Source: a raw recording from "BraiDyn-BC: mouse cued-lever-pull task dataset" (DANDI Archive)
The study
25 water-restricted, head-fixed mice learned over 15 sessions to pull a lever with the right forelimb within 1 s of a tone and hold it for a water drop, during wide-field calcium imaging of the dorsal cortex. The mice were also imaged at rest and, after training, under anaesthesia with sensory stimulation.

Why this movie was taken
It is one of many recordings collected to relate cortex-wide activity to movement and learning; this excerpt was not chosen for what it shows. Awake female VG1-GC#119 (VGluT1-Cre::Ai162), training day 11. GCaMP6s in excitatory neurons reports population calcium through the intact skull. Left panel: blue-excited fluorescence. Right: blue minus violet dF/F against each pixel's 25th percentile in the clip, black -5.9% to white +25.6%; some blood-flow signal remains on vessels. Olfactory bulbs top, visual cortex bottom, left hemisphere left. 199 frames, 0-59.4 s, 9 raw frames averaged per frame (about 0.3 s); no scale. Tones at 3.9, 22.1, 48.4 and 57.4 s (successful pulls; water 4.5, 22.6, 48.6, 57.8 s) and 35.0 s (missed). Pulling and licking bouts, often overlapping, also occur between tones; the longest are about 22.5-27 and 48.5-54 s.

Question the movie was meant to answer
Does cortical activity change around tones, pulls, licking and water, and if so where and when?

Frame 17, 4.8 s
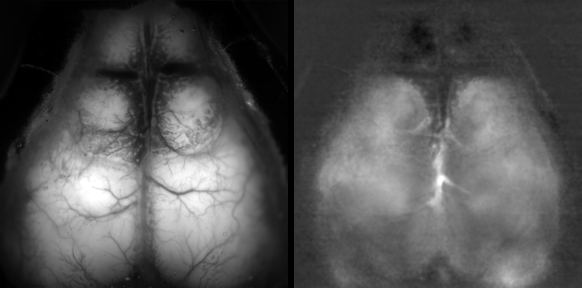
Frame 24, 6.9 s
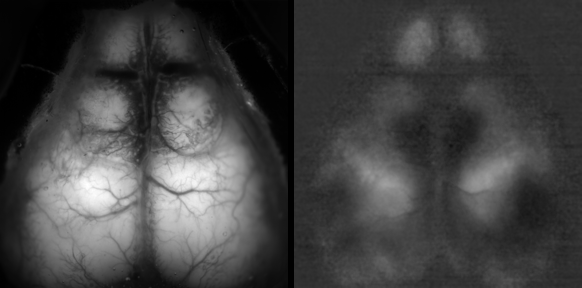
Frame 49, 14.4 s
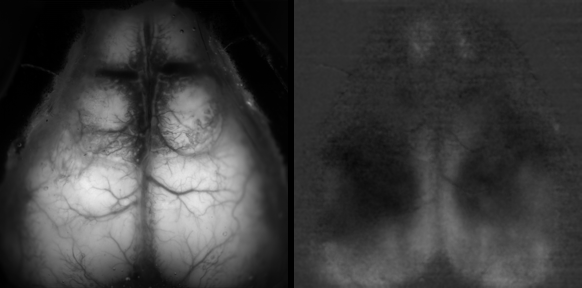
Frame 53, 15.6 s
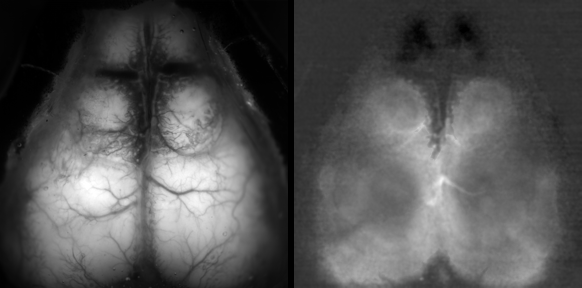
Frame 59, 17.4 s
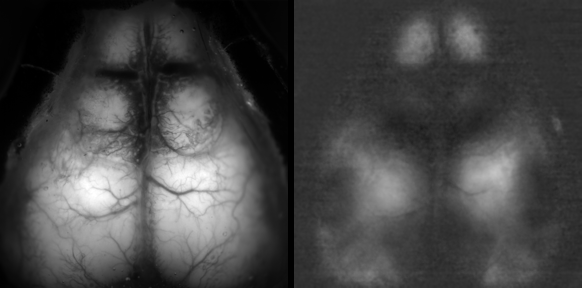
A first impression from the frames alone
Dark bulbs during medial or retrosplenial activity may mark an action about to start; bright bulbs with a similar cortical pattern may not. In the frames, medial or retrosplenial activity comes with bulbs far below baseline at 3.3, 15.0, 21.9 and 35.4 s, and each is followed by licking or pulling within about 1.1 s. At 55.8 s a strong medial frontal and retrosplenial pattern appears with bright bulbs, and the next recorded lick comes 1.9 s later. So one cortical pattern may occur in two states that differ in the bulbs. The notes describe the bulb dip but not this split. Exceptions exist: at 11.7 s bulbs are bright and a bout starts at 12.0 s, although that pattern lacks clear retrosplenial activity. Inference: a breath-hold, a change of sniff rate or neuromodulation accompanies commitment to act. VGluT1 is expressed in bulb output neurons, so a neural source is plausible, but blood volume could also darken the bulbs.

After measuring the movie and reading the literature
Olfactory bulbs dim as pauses between actions lengthen
In three mice, olfactory bulb fluorescence usually faded during pauses between bouts of pulling and licking (34 of 42 pauses), so dark bulbs before an action need not mean that the animal is about to act, although a small warning signal late in a pause is not excluded.

The first reader proposed that dark bulbs during medial cortical activity reveal commitment to act, and that bright bulbs at 55.8 s show the same cortical pattern without it.

The decisive tests are not available: breathing, pupil, a calcium-insensitive fluorophore and all sessions. What can be said comes from one-minute clips of three awake mice.

The bulb swings are real. Both bulbs move between -5.5% and +14%, also in blue-only fluorescence, with a violet estimate of about 1% and motion at most 0.08 px. Processing alone is unlikely to make them. It does clip the dips at the display floor in 16-80% of left-bulb pixels, averages over 0.3 s so breaths cannot be resolved, and damps dim bulbs in other mice. The clip also starts about 4 s before a tone. Blue-only data, not clipped this way, give the same results.

A similar cortical map does occur with different bulb levels: 55.8 s (bulbs +8.0%) matches 21.3 s (bulbs -4.9%) at 0.82. Only 2 of the reader's 4 dark frames resemble it at 0.5 or more. Bulb levels across similar maps are graded, and the single bright event occurs while bulbs fall after a long bout. A split into two states is therefore not shown.

Bulbs darken from start to end in 34 of 42 pauses in five awake movies. The decline with elapsed time, and the lag of bulb behind bouts, beat circular shifts in four of five movies; neither does in GC#48. Tones come only after 3-4 s without a pull, so dark bulbs before tones are expected. In this mouse's two task movies bulb level adds nothing measurable to elapsed time (AUC 0.76 to 0.76). At rest it had dark bulbs for most of 3-12 s without a bout, and a retrosplenial peak 7 s before one.

Evidence against this reading remains. Seven of seven dark stretches in the main movie meet a bout within 1.8 s. Low bulbs late in pauses precede action above chance in four of five movies, strongly in the main one (0.91-0.93, six pauses) but not on day 10 (0.43). Pooled gains of 0.075 and 0.096 are positive with intervals including zero.

The cause is untested. Bulb calcium sums over sniffs (PMC3610170) and the source paper says bulb traces match pupil; slower breathing or lower arousal in pauses would fit. Previous pulls confound lever-pull decoding in the same way in PMC9671502. The remaining addition is small: a counted fading of bulbs over pauses.

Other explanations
1. Preparatory or commitment state darkens bulbs beyond elapsed time. For: late-pause AUC above 0.5 in 4 of 5 movies; pooled gains positive. Against: intervals include zero; day 10 of the same mouse 0.43; uncued bouts start with neutral or bright bulbs (12.0, 17.9, 28.1, 30.6 s); long dark periods without action. About 15%.
2. Tone expectation or withholding. For: 4 of 7 dark stretches contain a tone before the bout. Against: darkening also in 5 of 5 rest pauses, without tones. About 10%, as an added part.
3. Blood volume, motion or processing. Against: blue-only gives the same results (36 of 42 pauses); violet estimate about 1%; bulb motion at most 0.08 px. Violet is reconstructed from 8-bit panels and is unusable in dim-bulb mice. About 5%.
4. Two discrete states with one cortical map. A similar map does recur with bulbs from -4.9 to +8.0%, but levels are graded and only one event is bright. Not testable from one clip.

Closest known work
Nearest, opened: PMC12307678, the same dataset: bulb traces follow pupil around pulls in one session. Left as new: counted fading over pauses, and the test of bulb level against elapsed time. Small addition.
PMC3610170 (opened, passages): awake bulb output-cell calcium predicted from sniff timing; sniff bursts sum even in clean air. Differs: odours, no task or cortex.
PMC7378796 (opened, passages): breathing and bulb input change with state in head-fixed mice. Differs: no action onset.
PMC9671502 (opened, passages): wide-field cortex decodes lever pulls; previous pulls confound this and need a lockout. Same confound; differs: cortex, not bulbs.
PMC9298976 (opened, passages): stimulation in rats increases sniffing, then locomotion. Differs: evoked, electrical, opposite direction.
PMC13313688 (not opened; search abstract only): retrosplenial cortex in context-dependent whisker responses.

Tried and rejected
Low bulb alone predicts onset above circular shifts in main and day 10, but not clearly at rest, GC#54 or GC#48 (p 0.31, 0.16, 0.07); it does not control elapsed time, so it is not support. Main movie alone, held out: bulb 0.67, elapsed 0.62, both 0.64, so bulb is not worse than elapsed time there. My earlier rejection of a shared cortical pattern was too strong and was withdrawn after searching all frames. The automatic quiet-period retrosplenial peak search found none in the main movie at its first threshold; a lower one was used. Searches on sniffing with reward and breathing with licking gave nothing directly relevant. Not run: pupil, breathing, GFP, all sessions.

